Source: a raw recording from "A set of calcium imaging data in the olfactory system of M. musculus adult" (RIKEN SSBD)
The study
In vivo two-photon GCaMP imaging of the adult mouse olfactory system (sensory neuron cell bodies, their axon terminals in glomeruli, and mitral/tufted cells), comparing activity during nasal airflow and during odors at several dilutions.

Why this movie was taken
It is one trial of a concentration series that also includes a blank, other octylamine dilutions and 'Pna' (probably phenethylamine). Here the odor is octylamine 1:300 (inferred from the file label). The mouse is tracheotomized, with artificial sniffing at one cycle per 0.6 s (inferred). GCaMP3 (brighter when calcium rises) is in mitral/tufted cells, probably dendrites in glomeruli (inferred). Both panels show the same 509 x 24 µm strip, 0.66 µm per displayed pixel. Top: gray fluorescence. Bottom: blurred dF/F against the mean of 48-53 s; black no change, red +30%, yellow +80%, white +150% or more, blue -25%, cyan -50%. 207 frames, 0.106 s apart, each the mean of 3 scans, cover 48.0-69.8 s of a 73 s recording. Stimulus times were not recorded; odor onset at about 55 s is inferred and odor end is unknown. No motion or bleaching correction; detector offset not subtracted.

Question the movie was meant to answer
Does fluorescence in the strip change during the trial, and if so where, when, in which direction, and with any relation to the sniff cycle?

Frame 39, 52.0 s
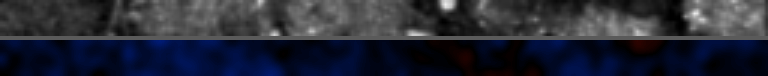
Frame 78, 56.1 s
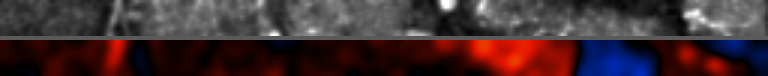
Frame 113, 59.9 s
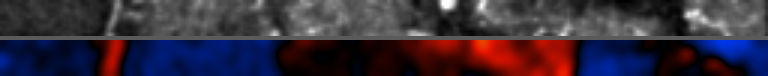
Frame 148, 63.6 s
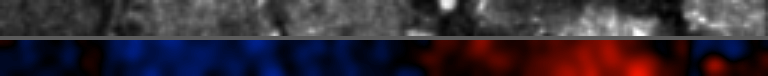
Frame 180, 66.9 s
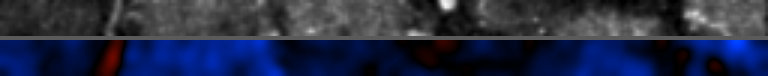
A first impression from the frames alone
Delayed, slower-looking rise around the bright gap cell. Seen: at 55.4-56.0 s the neuropil just past the gap is strongly raised, but the area around the bright cell body is near baseline, with only a faint rise at 56.1 s. By 57.3 s that area is clearly raised, even in a frame when the responding neuropil is comparatively weak. It stays raised through about 62.9 s, and a faint rise at the cell body remains in several later frames. Scattered light should follow the neuropil without a delay of about two sniffs, so it is a poor sole explanation. Inference: this may be a labelled soma or local processes integrating input slowly, or a separate, later-recruited cell. The notes treat the cell only as a landmark.

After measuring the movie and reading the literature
Late switch-on beside a bright olfactory bulb cell
In one of five trials a dim strip beside a bright cell in a mouse's olfactory bulb brightened abruptly about 1.6 seconds after the tissue next to it responded; the bright cell itself was not late in that trial, and what the strip is remains unknown.

What cannot be tested comes first. There is one trial per condition, no depth stack, no stimulus trace and no cell morphology, so the cause, the identity of the structure and its dependence on odor are open.

The first reader saw the area around a bright cell brighten about two sniffs after the octylamine-responsive tissue beside it. Measured separately, the two parts behave differently.

The patch beside the cell is late in 1 of 5 trials. With octylamine 1:300 the neuropil half-rises at 55.4 s, but the patch switches on at 57.0 s and is half gone by 60.5 s. The onset takes about two frames, so it is delayed rather than slow. The step survives subtraction of tissue on either of two sides and appears in both panels. It is the strongest late step in its own trial, and 13th of 1,425 blocks across trials by z; the twelve above it belong to a glomerular response in the blank. No other trial shows it after local subtraction, although Pna 1:300 has a marginal, earlier bump.

Light from neighbours does not explain the step. The neuropil was falling as the patch rose, and in the blank an equal brightening of the cell left no local patch, a test resting on one trial. In-plane movement is negligible. Movement in depth, or a source just above the strip's border, is not excluded. Three-scan averaging and smoothing blur the timing by about a frame and cannot make a 1.6 s lag.

The bright cell is not late here: it rises with the neuropil and later climbs gradually, under partial display saturation. Elsewhere its behaviour varies: a clear step in the blank and in Pna 1:900, marginal in Pna 1:300, gradual in octylamine 1:2700.

Two of my earlier statements did not survive checking. Patch and neuropil are not in sniff phase; they differ by about 120 degrees. And the blank is no silent control: a glomerulus on the left rises by about half from 56.15 s, with the bright cell following 0.4 s later. I therefore no longer claim that the cell acts independently of odor or glomerular drive.

The best reading is a separate labelled process or cell recruited late in a single trial, about 70% likely. The nearest paper opened, PMC6597857, already reports varied latencies and durations among neighbouring and sister tufted cells, and PMC8059884 reports input that builds over an odor presentation. What remains is one local, abrupt, unexplained event. The source paper was not available.

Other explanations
- Scattered or out-of-focus neuropil light: accounts for the early shoulder, not the step (falling neuropil, local subtraction z 10.0). About 3% as sole cause.
- Soma glow: an equal soma rise in the blank gives no local patch (n = 1 trial). About 2% as sole cause.
- Slow integration by the bright cell, as the first reader suggested: soma prompt, patch abrupt. About 5%.
- Movement in depth bringing a process into focus: in-plane landmarks stable and the patch decays smoothly over several seconds, but untested. About 13%.
- Glial or vascular signal: about 7%; expression restricted to mitral/tufted cells is itself inferred.
- Within the 70%: a dendrite of the bright cell rather than another cell. The blank, with the cell on and no patch, argues against obligatory coupling only.

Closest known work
- PMC6597857 (opened, passages), the nearest: artificial inhalation and two-photon imaging. Same: latency and duration differ between neighbouring and sister tufted cells. Differs: latencies are inhalation-linked. Left as new: one local step about 1.6 s after the neighbouring neuropil, in one trial.
- PMC8059884 (opened, passages): slow 'facilitating' rises of glutamate on mitral/tufted dendrites within an odor presentation. Differs: glomerular and graded, not an abrupt step in a gap.
- PMC3578271 (opened, passages): juxtaglomerular ON, OFF and inhibited responses, with spontaneous firing. Differs: most cells reproducible across trials; no late ON step in the passages read.
- PMC3610170 (opened, passages): population timing in anesthetized and awake mice; no single-cell late onset in the passages read.
- PMC4219419 (abstract only): heterogeneous mitral-cell odor responses.
- PMC3607817 could not be opened.

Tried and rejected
- Soma and patch as one delayed unit: rejected, half-rises 55.41 and 57.00 s.
- Patch as a weighted sum of soma, neuropil, middle glomerulus and dark gap: R2 0.55, residual -36 before and +35 x10^-3 after the step.
- In-plane movement: no matching shift; the vertical axis is weak on a strip this narrow.
- Patch and neuropil in sniff phase: withdrawn.
- 'Bright cell rises in all trials' and 'is not an odor detector': withdrawn. At 57-59.5 s Pna 1:300 is near zero (0.6%), and the blank contains a strong left-glomerulus response.
- dF/F colours near +30% were flattened by my decoding, so the gray panel was used for strong signals.
- Positive controls: the step measure finds the neuropil onset (z 22.2 main, 17.9 octylamine 1:2700) and the soma step in the blank (7.5). It also found the blank's glomerular response, which I had not looked for.
- Display effects: each frame averages 3 scans (0.106 s) and the panels are smoothed; this blurs timing by about a frame and spreads light by a few µm, and cannot create a 1.6 s lag. The clip does not cut out the transition. Strip edge: patch and soma are cut by the top border, so a source just outside the strip is possible.
- One literature search on plateau states gave nothing comparable.

